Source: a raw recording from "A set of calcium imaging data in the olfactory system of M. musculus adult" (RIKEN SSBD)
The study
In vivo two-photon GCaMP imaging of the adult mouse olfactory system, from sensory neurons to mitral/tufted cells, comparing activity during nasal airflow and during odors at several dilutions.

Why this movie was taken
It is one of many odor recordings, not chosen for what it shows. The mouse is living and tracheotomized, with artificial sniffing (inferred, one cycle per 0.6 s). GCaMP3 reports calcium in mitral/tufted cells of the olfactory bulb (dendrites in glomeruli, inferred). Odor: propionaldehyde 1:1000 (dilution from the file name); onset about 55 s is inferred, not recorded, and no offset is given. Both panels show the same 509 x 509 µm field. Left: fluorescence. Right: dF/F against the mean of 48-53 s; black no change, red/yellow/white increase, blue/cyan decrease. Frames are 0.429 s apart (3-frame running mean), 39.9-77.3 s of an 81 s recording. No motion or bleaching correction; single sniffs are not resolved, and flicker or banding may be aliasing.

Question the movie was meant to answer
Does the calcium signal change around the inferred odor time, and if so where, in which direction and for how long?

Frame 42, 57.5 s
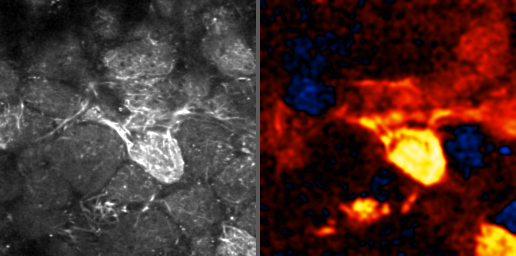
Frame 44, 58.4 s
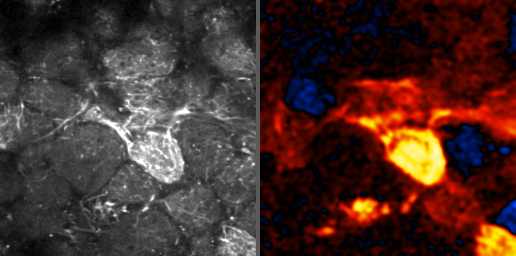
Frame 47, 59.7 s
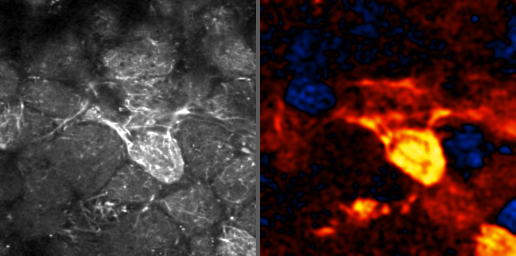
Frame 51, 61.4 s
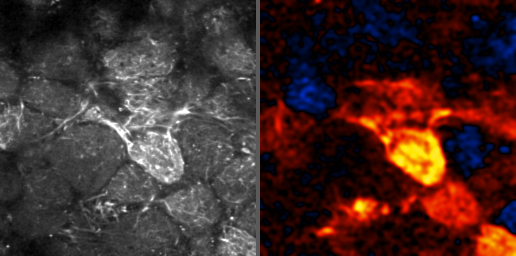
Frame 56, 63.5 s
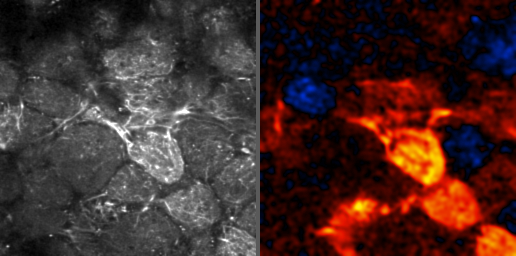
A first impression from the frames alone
Neighbour's suppression does not scale with the excitation next to it, yet lifts within about a second of the collapse. The neighbour's decrease stays similar from about 56.7 to 67.0 s while the central glomerulus falls to about a third of its peak. It then thins at 67.4 s and is near baseline at 67.8 s, while the central tuft is still clearly above reference. Simple proportional lateral inhibition from the central tuft predicts gradual weakening. The step-like course suggests (inference) odor acting directly on this glomerulus's own receptors, saturated inhibition, or a floor in which all airflow-driven calcium is already lost.

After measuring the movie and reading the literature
A quieted glomerulus stays quiet, then overshoots
In three of three odor trials in one mouse field, one small patch of the smell centre dimmed and stopped fluctuating for about ten seconds while the active patch beside it faded by about half, and when the odor response ended the quiet patch brightened above its starting level.

Not tested here, and needed for any cause: sensory input imaging, GABA-receptor blockade, a no-odor trial and sniff-resolved recording. What follows concerns one glomerular core, in one field, in three of three propionaldehyde trials.

During odor, this core beside the strongly excited central glomerulus dims and stays low while central fades. In the main movie it averages -8.5% with almost no slope as central falls from +120 to +59%. The course is flat in two trials and eases from -11.8 to -9.6% in the third. If 2-4% of central's light leaked into it, the true suppression would weaken modestly; halving is not reached even at 6%. Light leak appears small, because the central response is gone within a few pixels of its edge.

The core also becomes quiet. Its brightness wanders by 2.1-2.3% before odor and 0.45-0.53% during it, the level of an unresponsive area. Of 570 windows of that size, only one, on this core, quiets this much in all trials. Its absolute level is 248, 249 and 251 from starting levels of 271, 266 and 281. This supports the first reader's third suggestion, a floor at which fluctuating activity is gone. Two other suppressed glomeruli do not reach a repeatable level, so the claim stays with this one. Its onset decay (1.1-1.6 s) is slower than central's offset decay (0.43-0.68 s), which kinetics alone do not explain. That the lost activity was airflow-driven is inferred.

A floor weakens the reader's argument: a signal at its minimum cannot show whether the suppressing influence is weakening. The lower-right glomerulus also brightens as central fades, so their sum is nearly constant, and pooled inhibition would look flat too. Against equal pooling, that glomerulus is still at about +50 to +69% after the neighbour's release.

The offset was misread. The core crosses zero on its way to an overshoot of about 18-20%. Its half-release follows central by 0.13, 0.03 and 0.10 s, under one frame, so it never lifts first. The overshoot could be rebound, release from inhibition or residual odor; nothing separates them.

The running mean treats both periods alike and cannot produce the quieting. Nearest opened paper: mitral/tufted calcium suppression is usually accompanied by reduced glutamate, which leans towards reduced input. Suppression is also known to depend on baseline and to scale sigmoidally with excitation. The likely source paper could not be read. This is a clean case of known odor suppression, limited by a probable floor.

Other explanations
1. Inhibition proportional to the central tuft alone: predicts halving; not seen in 3 of 3 trials, nor after subtracting up to 6% leak. About 5%. A floor means strong graded inhibition staying above the silencing threshold is NOT rejected.

2. Pooled local excitation, the reader's own refuting condition: central plus lower-right changes only 139 to 122, 134 to 117 and 135 to 130, so a flat plateau is expected; not excluded. Frame-level correlation is weak (r 0.14, 0.12, 0.24). Adding the corner glomerulus gives 226 to 175, 225 to 173, 195 to 171. Against: after the neighbour's release the lower-right glomerulus still stands at +50, +48 and +69% around 69 s, so equal weighting fails at offset. About 15%, within saturating inhibition.

3. Scattered light from central: the response drops from about +218 units at x=180 to about zero by x=188, outside the ROI, so leak looks small but is not zeroed. About 10% as main cause of flatness; it cannot make the overshoot, which rises as central falls.

4. Motion, focus, bleaching: shift <=0.15 px; overshoot and repeats argue against. About 3%.

5. Neighbour lifts before central: rejected in 3 of 3; it never leads.

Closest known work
Nearest opened: PMC8059884 (abstract and Methods passages only). Mitral/tufted calcium suppression is nearly always accompanied by glutamate suppression, with little evidence for lateral suppression. Same: odor suppression of mitral/tufted glomeruli. Left as new: loss of fluctuation to a repeatable level for about 10 s, and the overshoot, in one glomerulus; neither was found in the passages read.

PMC11908152 (opened): suppression scales sigmoidally with mean excitation across concentrations. Differs: awake, across concentration rather than within a trial.

PMC6597857 (opened): detection of suppression with GCaMP6f depends on baseline activity, the same principle as a floor. Differs: single cells, inhalation-linked.

PMC6367436 (opened): strong lateral inhibition scarce and not distance dependent. Differs: optogenetic.

PMC13116878 (opened): basal glomerular activity partly driven by airflow. Differs: awake basal maps.

PMC7335155 (opened): odor antagonism in sensory neurons. Differs: input side, mixtures.

Economo et al. 2016, PMC6474342: tried, not openable.

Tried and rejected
Early lifting: rejected in 3 of 3. Motion and ROI choice: do not explain it. Frame tracking of central: r -0.42, +0.32, -0.70, inconsistent sign; difference correlations weakly positive (0.18, 0.45, 0.58), the sign of shared light or noise, not of inhibition. Pre-odor neighbour-central correlation weakly positive (0.28, 0.20, 0.16). A general floor across suppressed glomeruli: not supported, 1 of 3. Triangular glomerulus as a second case: it rises at odor end (to 28-29%) but from a positive level, so rejected.
Processing: the 3-frame running mean smooths both periods equally, so it cannot create the SD drop, but it blurs onset and offset by about a frame. Fixed-contrast 8-bit display, light smoothing and video compression could change percentages; the drop was measured within the same ROI and file and only 1 of 570 windows showed it in all trials. The 48-53 s reference cannot create the absolute plateau agreement. The 39.9-77.3 s excerpt hides full recovery.

